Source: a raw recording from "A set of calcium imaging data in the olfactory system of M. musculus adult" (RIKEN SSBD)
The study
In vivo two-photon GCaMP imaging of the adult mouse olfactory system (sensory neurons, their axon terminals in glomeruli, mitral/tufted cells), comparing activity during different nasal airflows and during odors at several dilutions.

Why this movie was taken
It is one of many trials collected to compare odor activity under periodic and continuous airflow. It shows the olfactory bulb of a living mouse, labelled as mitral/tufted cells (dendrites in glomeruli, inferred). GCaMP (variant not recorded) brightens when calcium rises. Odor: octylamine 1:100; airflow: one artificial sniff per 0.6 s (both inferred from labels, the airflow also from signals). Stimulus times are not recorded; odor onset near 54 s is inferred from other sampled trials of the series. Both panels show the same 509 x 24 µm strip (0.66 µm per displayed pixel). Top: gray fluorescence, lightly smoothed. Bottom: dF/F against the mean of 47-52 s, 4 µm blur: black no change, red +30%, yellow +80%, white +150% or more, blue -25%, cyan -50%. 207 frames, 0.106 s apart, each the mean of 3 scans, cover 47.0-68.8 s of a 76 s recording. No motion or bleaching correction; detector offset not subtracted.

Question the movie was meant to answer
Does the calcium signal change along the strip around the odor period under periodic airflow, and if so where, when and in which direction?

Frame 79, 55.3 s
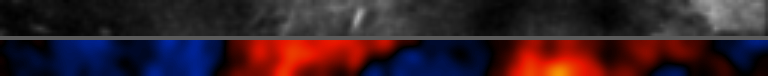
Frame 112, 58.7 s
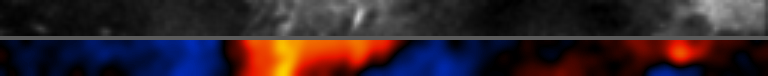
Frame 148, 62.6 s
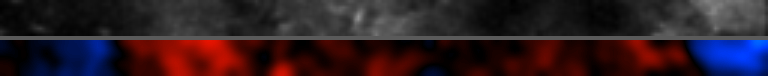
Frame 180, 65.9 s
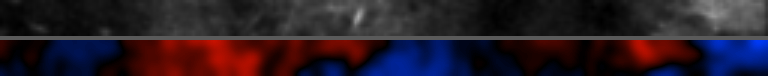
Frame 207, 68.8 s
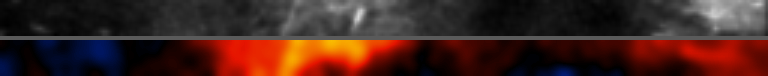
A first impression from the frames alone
The same neuropil changes from sniff-by-sniff firing to a more tonic rise. Seen: in the kymograph this site gives ten deeply modulated peaks during odor, with troughs falling close to baseline. After a quiet interval it steps up near 63.2 s and ramps; from about 65 s the signal stays raised with only shallow sniff modulation. Inference: GCaMP kinetics alone cannot explain the filled late troughs, because the same pixels nearly emptied from larger peaks during odor. A sustained current, persistent dendritic activity or reduced inhibition between sniffs would fit.

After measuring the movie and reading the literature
A late calcium rise after odor, hardly sniff-locked
In one strip of mouse olfactory bulb, brightness swings strongly with each artificial sniff during the odor; about two seconds after the odor response ends, a slow rise begins that adds little to the sniff rhythm, and this late rise appears in all four trials of the same field, two of them without sniffing airflow.

First, what could not be tested: there was no odor-free trial, no depth measurement and no cell labelling. So odor dependence, axial focus and mechanism are open, and everything here comes from one field and one odor.

What is seen: during the odor, the glomerular dendrites swing strongly with each artificial sniff. At the kymograph site the signal returns to baseline, then from about 62.8 s rises again with little added sniff swing. Extra swing per unit of extra mean was 0.91 during odor and 0.19 late; in the second periodic trial, 0.95 and 0.04. Matching sniffs by mean is the sharper test. It cannot be done at this site in the main movie, but in trial 15 seven odor sniffs swing 0.072-0.083 and eight late sniffs of similar mean only 0.012-0.049.

The first reading needs correcting in two ways. Odor troughs are not near baseline and equal the late troughs at this site (0.086 and 0.089); in the core, late troughs are lower. The gap is also not quiet everywhere, since 270-300 px keeps a tail. The late signal is best described as a tonic component added to a roughly normal rhythm. 'The same neuropil' is uncertain: the core maps match, at 270-300 px they differ more than late maps differ between trials, and at the flank the late map is too variable for a firm claim.

The late rise occurs in four of four trials, with similar absolute size under continuous airflow (+0.040 to +0.049), so it does not need sniff pulses. A returning odor is unlikely because the strongly odor-driven right glomerulus starts the late period below baseline; but it later exceeds baseline, so the late rise may not be unique to this glomerulus. Lateral motion and neighbor spill do not explain it. Blood-flow, glial or axial focus effects are less likely but not excluded. A suppressed left region recovers meanwhile, which would fit release from inhibition, by correlation only.

The nearest paper opened shows tonic versus breathing-coupled glutamate input in single glomeruli (PMC8059884); mitral off-responses are also known (PMC4219419). What remains new is the delay, the sniff-coupling measurement in the same pixels and the similar size across airflows. I score it as a repeatable new case of known post-odor and tonic activity. Sustained current, persistent dendritic activity and disinhibition remain untested.

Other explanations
1) One set of cells changes firing mode (first reader): about 30%. For: core maps alike. Against: 270-300 px maps. A sustained current is not distinguishable from lost inhibition by calcium alone.
2) Release from inhibition or rebound, as a mechanism for either reading: about 35%. For: the far-left region (30-110 px) is suppressed from 55 s and recovers as the rise builds, in 4 of 4 (in the main movie still z -6.5 late). Correlation only.
3) Residual or second odor delivery: about 8%. Against: the right glomerulus, driven by odor from 0.336 to 0.534, is at 0.278 at 63.2-65.6 s. Against that rejection: it later exceeds baseline (0.350; trial 15 0.420 against 0.349). No valve trace.
4) Indicator kinetics or saturation: about 3%. The mean-matched swings of trial 15 and the emptying at the kymograph site speak against it.
5) Focus drift: about 7%. For: axial shift unmeasured; texture of the 20-120 px region changes with its own activity; right-end registration drifts 0.5-0.7 px. Against: four repeats at the same trial time, 400-460 px texture and pattern steady late (correlation 0.978-0.992).
6) Slow blood-flow, glial or out-of-focus signal: about 10%, not excluded.
7) Spill from left neighbor (140-210 px): about 2% at the kymograph site; after regressing it out +0.039 to +0.049 remains, though it reduces 215-235 px to +0.018 to +0.029.

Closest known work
Nearest: PMC8059884 (opened, passages): glutamate onto M/T dendrites can be respiration-coupled or tonic, the same glomerulus either way for different odorants, sometimes returning slowly after offset. Same: phasic and tonic in one glomerulus. Differs: input signal, across odorants, not within a trial after a gap.
PMC4219419 (opened, passages): mitral cells occasionally show off-responses; slow and delayed responses. Differs: no sniff-swing test in the passage seen.
PMC6597857 (opened, passages): prolonged excitation after an artificial inhalation, possibly shaping tonic excitability. Differs: follows the inhalation directly.
PMC3578271 (opened, passages): juxtaglomerular offset responses; other cells, transient.
PMC4254087 (opened, passages): long spontaneous rat mitral bursts, breathing-entrained.
PMC12044044 (opened, passages): long-lasting tufted-to-mitral excitation, a candidate mechanism.
Patterson et al. 2013 (cited; title recalled) not found; lead only. Left as new: the delay, the low sniff coupling measured in the same pixels, and the similar size with and without sniff airflow.

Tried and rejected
'Troughs near baseline, then filled': rejected in absolute units. Mean-matched test in the main movie at the kymograph site: no overlapping sniffs, so the main movie alone cannot supply it. Clean different-dendrite claim at the flank: weakened by variable late maps and trial 14. Neighbor spill, frame repeats, saturation at the site: rejected. Projection and averaging: a 3-scan mean (about 0.1 s) would shrink a 0.6 s rhythm by only about 5% (calculation), equally in both periods, so it cannot create the change; but one optical plane and blurred display mix neighboring dendrites, and could create 'same neuropil'. Excerpting: the main clip ends at 68.8 of 76 s and trial 15 near 72.9 s, still raised, so its end is unknown. Correction to the first draft: I had written 0.3 s averaging; it is about 0.1 s.

